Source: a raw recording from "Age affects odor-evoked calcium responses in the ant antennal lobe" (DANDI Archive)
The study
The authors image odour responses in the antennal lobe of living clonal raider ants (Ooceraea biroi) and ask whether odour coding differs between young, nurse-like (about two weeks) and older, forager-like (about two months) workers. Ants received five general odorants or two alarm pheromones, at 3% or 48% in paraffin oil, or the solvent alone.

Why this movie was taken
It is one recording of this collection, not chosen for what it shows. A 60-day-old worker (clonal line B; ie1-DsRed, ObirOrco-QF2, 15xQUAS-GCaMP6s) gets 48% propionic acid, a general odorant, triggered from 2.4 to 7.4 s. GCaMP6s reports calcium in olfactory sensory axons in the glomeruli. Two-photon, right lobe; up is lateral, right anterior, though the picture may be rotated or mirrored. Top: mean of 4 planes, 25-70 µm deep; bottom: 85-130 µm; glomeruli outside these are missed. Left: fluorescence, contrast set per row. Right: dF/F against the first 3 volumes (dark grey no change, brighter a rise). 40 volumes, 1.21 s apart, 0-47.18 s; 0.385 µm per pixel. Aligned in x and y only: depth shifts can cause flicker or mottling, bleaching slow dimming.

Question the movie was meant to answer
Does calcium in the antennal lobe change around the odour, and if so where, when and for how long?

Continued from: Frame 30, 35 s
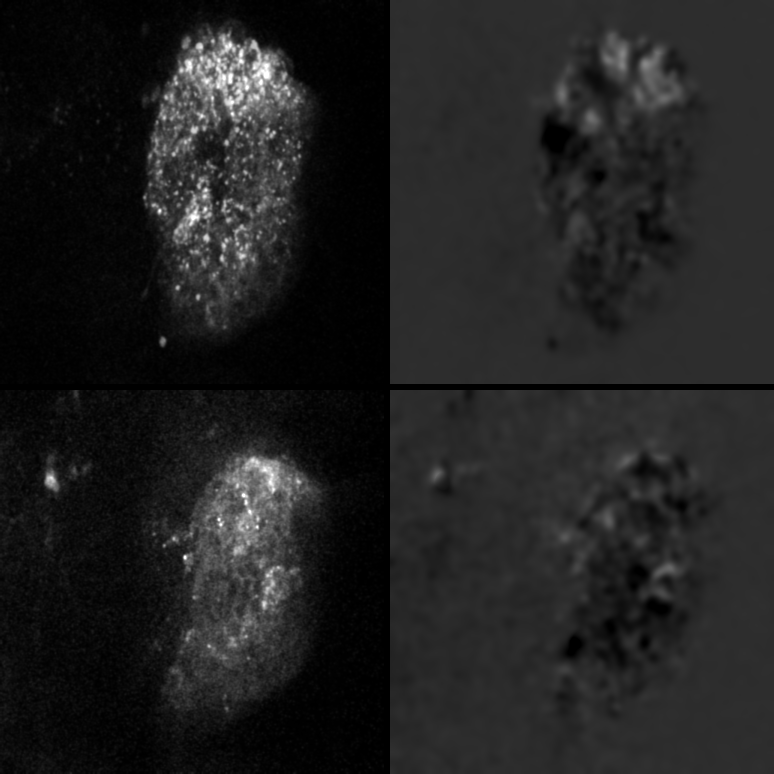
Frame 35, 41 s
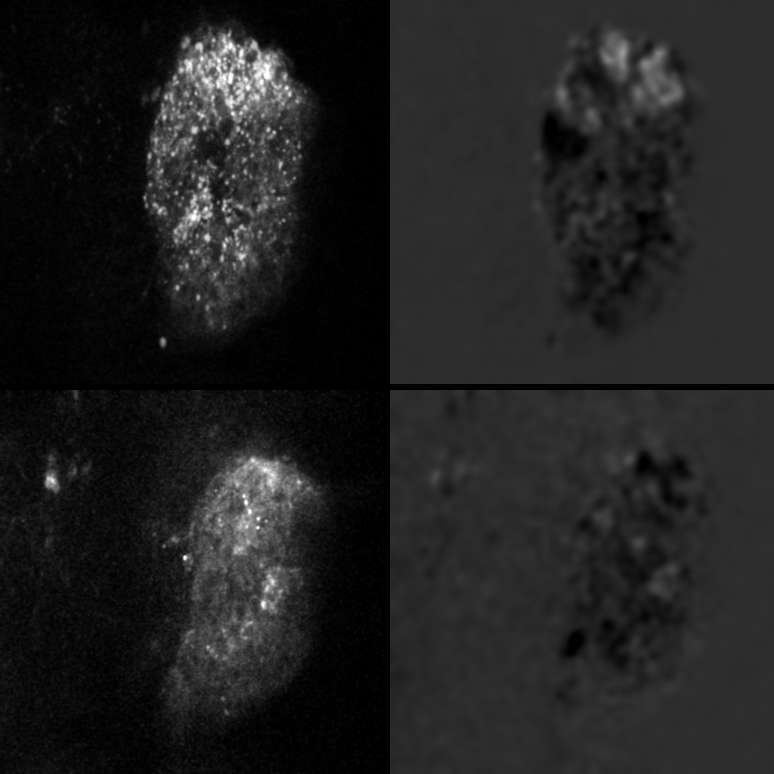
The shallow lateral glomeruli hold their late calcium rise, while the deep lobe has mostly settled without a new response. In the shallow lobe, the bright lateral patches, about 20-35% above baseline, and the dark posterolateral patch keep their places in every volume, while the medial lobe darkens modestly at 40-41 s. Puncta within these patches remain recognisable as they brighten or dim, and nearby tissue does not change alike. Sustained calcium entry in some terminals and lasting suppression in others is therefore likelier than displacement alone, although a slow local depth drift could add to both.

Deep mottling eases by 36 s and returns only mildly at 40 s. The medial glomerulus loses the broken arcs of 35 s and becomes a weak, filled patch that holds from 36 to 41 s. It stays even when the posterior processes are dim, so not all of its signal comes from the brief movements. Slight residual calcium remains possible about 34 s after the trigger ended, but lasting displacement could also produce it.

The lateral-anterior region now contains dark spots, with no compact rise, and ends slightly below its surroundings, which have themselves lost about 7%. Drift or bleaching could explain this; axons firing below their resting rate is possible but untested.

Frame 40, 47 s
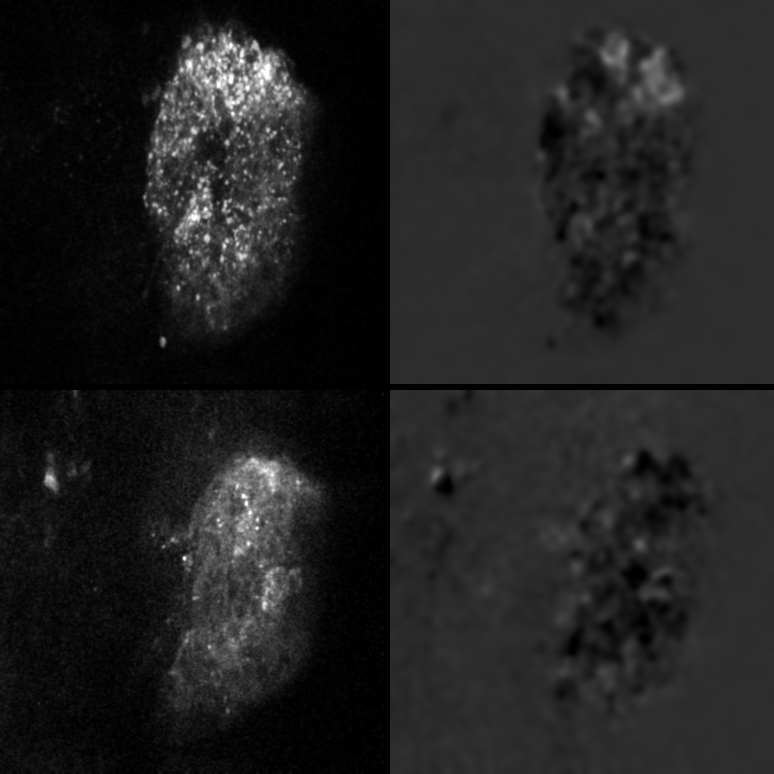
The medial glomerulus probably holds little or no residual odour-driven calcium by the end of the recording, almost 40 s after the trigger ended. Its weak, filled patch lasts through 42 s, is nearly gone one volume later, and returns only as thin arcs at 45 and 47 s, beside a dark patch. Axon calcium could fall that quickly, but its repeated return as arcs during mottling fits labelled rim axons moving in and out of depth. The steadiness I cited at 41 s was therefore weaker evidence for residual calcium than I suggested. The structure well posterior to the lobe brightens at 44 s, then becomes a bright-dark pair at 45 and 47 s, also pointing to displacement.

The lateral-anterior glomerulus shows no renewed rise, so it remains the clearest direct response: visible by 6 s, strongest around 10 s and near baseline by about 28 s. The shallow lateral glomeruli are still about 25% above baseline, slightly less than at 41 s, and the posterolateral patch is a little less dark. Slow decay of late calcium changes in sensory axons would fit this, with local drift the main alternative.

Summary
Olfactory sensory neurons send odour information from the antenna to the ant's antennal lobe, where their axons end in glomeruli sorted by receptor. Receptor-Orco channels depolarise the neurons, spikes bring calcium into the terminals, and GCaMP6s reports it. Before the odour, resting fluorescence outlined the lobe and showed no clear activity. By 6 s, calcium was rising in one deep glomerulus at the lateral-anterior end. It peaked around 10 s at about 70% above baseline, was down to about half its peak by 14-17 s, a quarter by about 24 s, and near baseline by about 28 s. A second deep glomerulus, about 32 µm medial, brightened from 7 s, mainly around its rim, and peaked near 11 s; its first rise came while the deep lobe was calm, but its later arcs partly followed tissue position. Shallow glomeruli changed more slowly: a posterolateral patch darkened from about 4 s, its dark area later spread toward the lobe edge and lasted, and anterior-lateral patches dimmed from about 9 s, then rose above baseline after about 25 s and stayed there, with another at the lateral tip rising from about 17 s. The brain probably shifted in depth repeatedly, notably near 13, 18, 29, 31 and 34 s.

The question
Calcium does change around the odour. The deep lateral-anterior glomerulus rises from about 6 s to 25-28 s, outlasting the trigger by roughly 18-20 s: the 13 s frame shows it raised, the 25 s frame fading, and it is absent at 34 and 47 s. The medial glomerulus also responds, from 7 s; it brightens again in a second trial with this acid in the same ant, but how long it lasts here cannot be separated from movement. In the shallow lobe, slow dimming followed by a late lateral rise (19, 35 and 47 s) nearly repeats in that second trial and is absent with 3-hexanone, so it is probably odour-linked calcium, with recurring local displacement not excluded. Only the early posterolateral dark spot also appears with 3-hexanone, so it may not be specific to the acid. Without a solvent control, airflow or contaminants cannot be ruled out as causes.

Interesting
1. The lateral-anterior calcium stays raised long after the odour trigger. Lingering acid, prolonged receptor firing or slow calcium clearance could explain this. I am fairly confident of the persistence, not its cause. In the second trial this glomerulus rises less and recovers sooner, so its response may adapt or vary. Measuring odour at the antenna with a photoionisation detector, recording from sensilla and repeating at 3% would help.

2. The medial glomerulus has a bright rim and darker core, even in raw fluorescence. Its Orco-positive terminals may occupy the rim, leaving the core to other neurites, as in honeybees. My confidence is moderate for the anatomy, low for rim-confined activity, because in the second trial the response fills the glomerulus. Membrane-GFP with synaptic and projection-neuron labelling would test it.

3. Shallow anterior-lateral glomeruli dim, then rise late, while a posterolateral patch stays dark. Odours can suppress basal firing of sensory neurons in flies (PMC5676773), and fly sensory axons can respond after odour offset (PMC5960692); presynaptic inhibition is another possibility. My confidence that calcium changes is moderate, in the mechanism low. Three-dimensional alignment against a calcium-insensitive label, solvent trials, sensillum recordings and GABA-receptor blockers could distinguish them.

